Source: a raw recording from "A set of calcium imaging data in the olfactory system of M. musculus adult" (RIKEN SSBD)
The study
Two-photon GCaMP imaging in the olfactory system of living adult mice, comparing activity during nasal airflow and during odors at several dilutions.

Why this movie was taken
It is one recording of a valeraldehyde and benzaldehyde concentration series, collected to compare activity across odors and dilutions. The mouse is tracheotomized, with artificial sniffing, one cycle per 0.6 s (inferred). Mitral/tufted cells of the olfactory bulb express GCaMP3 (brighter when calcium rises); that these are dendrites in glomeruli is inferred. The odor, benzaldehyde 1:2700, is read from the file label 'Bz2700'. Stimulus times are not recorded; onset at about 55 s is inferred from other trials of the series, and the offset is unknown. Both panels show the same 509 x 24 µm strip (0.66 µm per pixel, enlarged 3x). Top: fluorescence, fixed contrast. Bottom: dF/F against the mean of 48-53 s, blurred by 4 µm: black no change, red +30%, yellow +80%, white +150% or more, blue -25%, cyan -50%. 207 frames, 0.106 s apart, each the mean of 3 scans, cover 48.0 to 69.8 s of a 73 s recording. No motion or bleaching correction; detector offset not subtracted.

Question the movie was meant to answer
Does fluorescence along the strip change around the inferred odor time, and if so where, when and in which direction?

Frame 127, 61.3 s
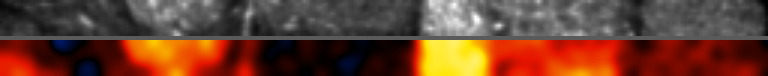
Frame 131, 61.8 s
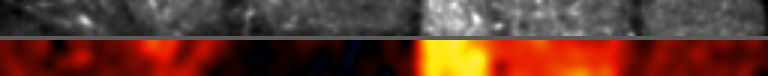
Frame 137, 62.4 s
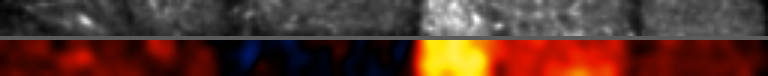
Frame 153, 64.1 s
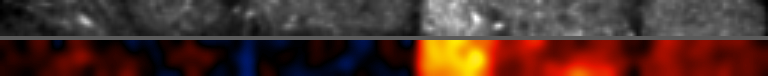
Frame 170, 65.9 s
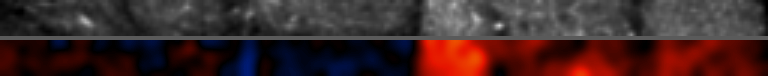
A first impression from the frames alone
One glomerulus holds its full response for about 2 s after its neighbours collapse, then decays in sniff-sized steps. Seen: the first glomerulus and strip-edge tufts fall steeply from about 61 s. The second stays near 85-100% until about 63.5 s, halves over about 1.5 s with partial recoveries each sniff, and reaches baseline near 67.7 s. It is at or near its maximum at 61.0 s, while the first is already weakened. Known: GCaMP3 decay should be similar in both tufts, so it should not explain the difference, and slow return of glutamate input is reported in some glomeruli. Inference: sensory axons of this receptor keep firing (slow ligand loss or odor retained in mucus), or the tuft sustains itself by dendritic excitation. A late flat plateau followed by decline looks more like residual odor staying above receptor saturation than like passive decay.

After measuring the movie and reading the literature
One glomerulus outlasts others, in changed sniff phase
In one recording from one mouse, an odor-responding unit of the olfactory bulb stayed active about four seconds longer than several units that switched off together, and its small sniff-by-sniff rises then came about half a sniff cycle away from where they were during the odor, for a reason that is not known.

What cannot be tested comes first: valve times, airflow and sensory-axon activity are not recorded, and this dilution was filmed once. Any cause is inference. The predicted lengthening of the plateau with concentration came out against the first reader: at benzaldehyde 1:100 the same glomerulus is nearly silent by 59.5 s.

What is seen: during benzaldehyde 1:2700 the second glomerulus outlasts three other structures by about 4 s at half-fall, uniformly across its width. It is neither slow indicator nor saturation, because the same tuft decays in under 0.8 s after dilute valeraldehyde and brightens twice as much at 1:300. It is not a full hold, since it steps down 15-20% with the others, and it is not alone, since G3 and G4 persist. The plateau-and-tail in this glomerulus repeats in 0 of 4 other movies; some glomerulus has a clear multi-second tail or rebound in 2 of 4.

Its sniff rhythm also changes place. With a non-responding bright structure as a clock, the phase moves by about 150 degrees across the inferred offset, at nearly equal brightness, in two separate corners and with any cycle left out. Across all measurable glomerulus-trial pairs the shift exceeds 120 degrees in 3 of 11, one of which may be scattered light; it is 66-90 degrees in 4 and under 30 in 4. After-odor phases gather at 163-230 degrees in 10 of 11, but one glomerulus holds that phase before odor too. Low signal alone does not explain it: at matched means, G1 and G2 are near 20 and 14 degrees during odor and near 200 after, though in different trials.

The best account is odor or a product of it retained in the nose (about 55%). A shared fall near 61.2 s in all five movies, and the return of the first glomerulus after silence at valeraldehyde 1:300, favor it. Against it, the first glomerulus starts earliest in all five trials but stops first, and nothing returns in G1 or G2 at benzaldehyde 1:100. Tubing residue, tonic drive shaped by an airflow rhythm, and disinhibition remain open.

Averaging three scans and cutting the last 3 s of the recording could not make the tail or invert a 0.6 s rhythm, but they hide how later tails end.

Slow glomerulus-specific returns after offset are published (PMC8059884), and odor-driven phase shifts are known (PMC7378796). What is left as new is a small, mixed set of within-trial phase changes after odor, and the probable source paper could not be checked.

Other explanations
Residual odor in tubing or mask (about 15%): gives a tail; the phase change argues against it only if concentration does not itself shift phase.

Tonic drive or network activity, including self-sustained tuft activity, patterned by an airflow-locked rhythm (about 15%). For: the late phase already exists before odor in G1b at 188-194 degrees (Bz2700, Va300, Va2700). Against: it is absent in G2 after larger responses in other trials.

Weak drive simply peaks late (overlaps the above). For: weakly driven G1b at Va2700 is at 176 during odor. Against: at matched mean signal, G1 is at 20 during odor (Va8100, mean 1.11) but 204 in its Va300 rebound (mean 1.06), and G2 is at 14 during odor (Va2700, mean 1.02) but 199 in its tail (mean 1.30).

Release from lateral inhibition (about 8%): G2 falls rather than rises when G1 stops; its slow rise at 58-61 s could be partial release.

Valve open to 63.5 s (about 3%): against, shared fall near 61.2 s.

Imaging artefact (about 4%): G2 in Bz2700 has raw sniff amplitude 0.025 against 0.0014 in the dark gap beside it, so scatter does not explain it; motion cannot invert sign at equal brightness.

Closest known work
Nearest opened: PMC8059884 (passages), glutamate input to M/T dendrites in mice with 2 Hz inhalation. Same: 'prolonged increases that returned slowly to baseline after odorant offset', differing by glomerulus and odorant; less inhalation coupling at higher concentration, with sorption or clearance suggested for odorant differences. Left as new: within-trial contrast of phase during and after odor, and rebound after silence; neither appears in the passages read.

PMC13066794 (passages): odor information lasting many seconds after offset in mouse bulb; patterns inverted across the population, no sniff phase in passages read.

PMC13684750 preprint (passages): metabolite input delayed, weakly sniff-modulated and slow to decay; lags about 40-200 ms, no after-odor phase in passages read.

PMC11908152: M/T glomeruli whose response falls at high concentration, attributed to inhibition.

PMC6597857: M/T responses outlasting sensory input after a single inhalation; source unclear, much shorter.

PMC7378796: sniff locking and odor-evoked phase shift of mitral cells; phase change with drive is therefore known in kind.

PMC3610170: offset responses from sniff bursts; here the rhythm is constant.

PMC4672005 and PMC6826284: opened, nothing relevant matched. Patterson et al. 2013 recalled, not found.

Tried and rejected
Indicator decay, indicator saturation, duplicate frames, in-plane motion, unequal G2 sub-regions. Reset of the sniff machine: the clock structure keeps phase, with before and after windows within about 12 degrees in the movies. Scatter: rejected for Bz2700 G2, NOT rejected for Va300 G2. Rejected claims: 'only one glomerulus', 'full response held', 'higher concentration gives longer plateau', and my own broader claim that after-odor activity in general sits opposite in the cycle (3 of 11). The thin process also inverts in Bz100 and Va300 but is not a glomerulus and may carry G1b's signal, so it is not counted; edge tufts in Bz2700 show a very weak late -168, with decline complete, also not counted. Display averaging of 3 scans (0.106 s, 5.65 frames per sniff) slightly reduces sniff amplitude but cannot alias or invert this rhythm. The movie excerpt ends at 69.8 of 73 s, so the ends of some tails and the Va300 rebound are not seen. All ten searches used.

